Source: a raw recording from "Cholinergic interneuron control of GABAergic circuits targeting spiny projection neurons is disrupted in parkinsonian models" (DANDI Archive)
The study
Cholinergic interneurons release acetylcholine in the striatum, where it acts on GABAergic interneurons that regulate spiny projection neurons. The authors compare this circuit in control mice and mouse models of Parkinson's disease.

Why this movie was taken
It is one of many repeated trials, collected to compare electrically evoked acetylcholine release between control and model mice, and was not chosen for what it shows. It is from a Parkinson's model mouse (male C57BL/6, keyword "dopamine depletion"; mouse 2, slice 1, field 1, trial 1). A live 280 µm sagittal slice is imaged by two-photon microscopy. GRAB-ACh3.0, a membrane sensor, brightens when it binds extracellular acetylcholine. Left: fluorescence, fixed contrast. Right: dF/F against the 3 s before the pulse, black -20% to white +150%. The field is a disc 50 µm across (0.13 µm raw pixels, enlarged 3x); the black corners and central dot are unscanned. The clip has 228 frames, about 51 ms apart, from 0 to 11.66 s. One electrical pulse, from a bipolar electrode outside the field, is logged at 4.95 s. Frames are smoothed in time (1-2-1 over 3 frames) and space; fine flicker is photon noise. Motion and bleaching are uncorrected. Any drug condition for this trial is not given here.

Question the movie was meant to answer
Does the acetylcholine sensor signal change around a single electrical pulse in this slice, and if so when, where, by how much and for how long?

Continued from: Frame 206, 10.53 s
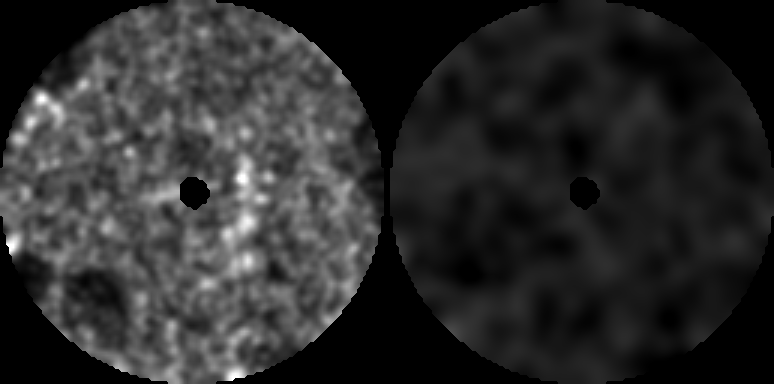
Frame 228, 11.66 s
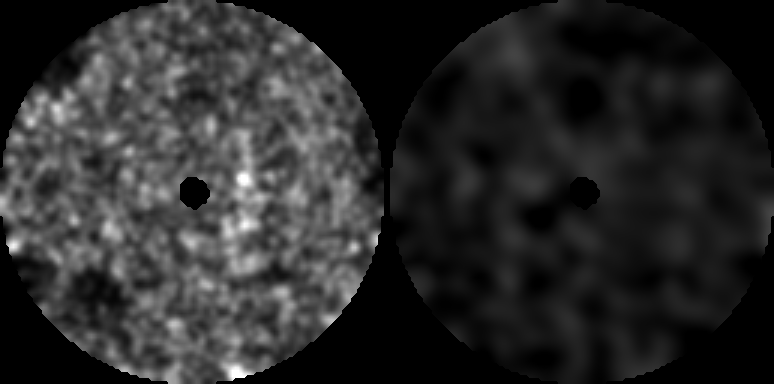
The neuropil ends the recording with no late release, about 6.7 s after the pulse. The dF/F map has sagged to about 5% below its reference, probably by bleaching; its stronger mottling at 11.66 s is probably noise, since the last frame has no later neighbour to average with. The chain's lowest bead and the line into the centre flicker in single frames but hold their places on average, so both are fixed structures.

Over the whole trial, one pulse produced one broad rise, averaging about 22% above the level just before the pulse, locally about 10 to 30%. It peaked at 4.98 to 5.03 s, fell with a time constant near 0.15 s and was gone by about 5.4 s. Cholinergic axons in this dopamine-depleted slice therefore probably still release acetylcholine together. The smooth decay and the lack of signal in the unlabelled profile argue against a stimulus artefact. The quick fall suggests that the sensor lets go faster here than its published off times of 0.9 to 3.7 s (PMC9363114), so brief, small spontaneous events are less firmly excluded than I implied. Whether this release is weaker or stronger than normal needs control mice and repeated trials.

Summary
Cholinergic interneurons supply the striatum with acetylcholine through dense axons; diffusion and acetylcholinesterase remove it. GRAB-ACh3.0 on neuropil membranes reports the transmitter that reaches them. From 0 to about 4.8 s the neuropil showed only rearranging mottling on a slow field-wide decline, from about 9% above the reference to 2% below it. Control slices begin the same way, so this is probably bleaching. No coordinated release was detectable, although small or asynchronous events could be hidden. At the pulse (4.95 s) the signal rose across most of the field, averaging about 9% at 4.93 s, where smoothing and scan timing bring in later light, and 20 to 21% at 4.98 and 5.03 s. Many axons probably released together. The signal had more than halved by 5.19 s and was gone by about 5.4 s, as transmitter was cleared and left the sensor. The tissue also shifted by 0.2 to 0.3 µm with the pulse and relaxed over the next few seconds, too little to produce the rise. No second release or rebound appeared up to 11.66 s, while the field sagged slowly to about -5%. The bright chain, the streak and the unlabelled profiles are fixed structures.

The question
Yes: the sensor signal rises once, at the pulse. Averaged over the field it peaks about 22% above the level just before the pulse, at 4.98 to 5.03 s. It halves by about 5.19 s, with a time constant near 0.15 s, and is within noise by about 5.4 s, lasting roughly 0.45 s. It covers most of the neuropil with no point source, stronger opposite the unlabelled profile (about 28%) than along the rim beside it (about 11%), about half the average on the bright chain, and nearly absent in the profile. The centre leads the rim on both rise and fall, as it tends to in the other recordings, so this is probably scan order and not a spreading wave. Onset is known only to within a frame or two. The smooth decay, the silent profile and the small size of the tissue shift argue against a stimulus artefact. Single trials opened for comparison peaked at about 5 and 12% in two control fields and 53 to 98% in three other model fields, including 53% in another slice from this mouse. With that much spread and unknown sensor level, stimulus distance and drug condition, this trial cannot show whether release differs from control mice.

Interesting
1. The evoked signal fades with a time constant near 0.15 s, far faster than the published off times of 0.9 to 3.7 s (PMC9363114). The five other recordings also fade fast, at about 0.2 to 0.4 s, so the sensor can let go quickly in this tissue, and the decay may partly track clearance. In other slices an acetylcholinesterase-inhibiting drug lengthened such signals (PMC13449880). Confidence is high for the fast fall and low for how clearance and unbinding share it. An acetylcholinesterase inhibitor here would test this; tetrodotoxin should abolish a true transient.

2. No dip or rebound stands out from the slow decline by more than about 1%, although cholinergic interneurons can suppress one another's firing through GABAergic cells (PMC7547109). Tone may be low, the pause weak, or the dip hidden by noise and bleaching. Confidence is low. Averaged trials, bleaching correction and a muscarinic antagonist to reveal occupied sensor would test this.

3. The bright chain rises only about 8 to 12% while the field rises 20%, and it stays low through the decay. Its extra brightness may be sensor inside a cell, occupied sensor or autofluorescence. Confidence is moderate that it responds less and low for the cause. Saturating acetylcholine, repeated trials and a marker for cholinergic axons would separate sensor distribution from release sites.

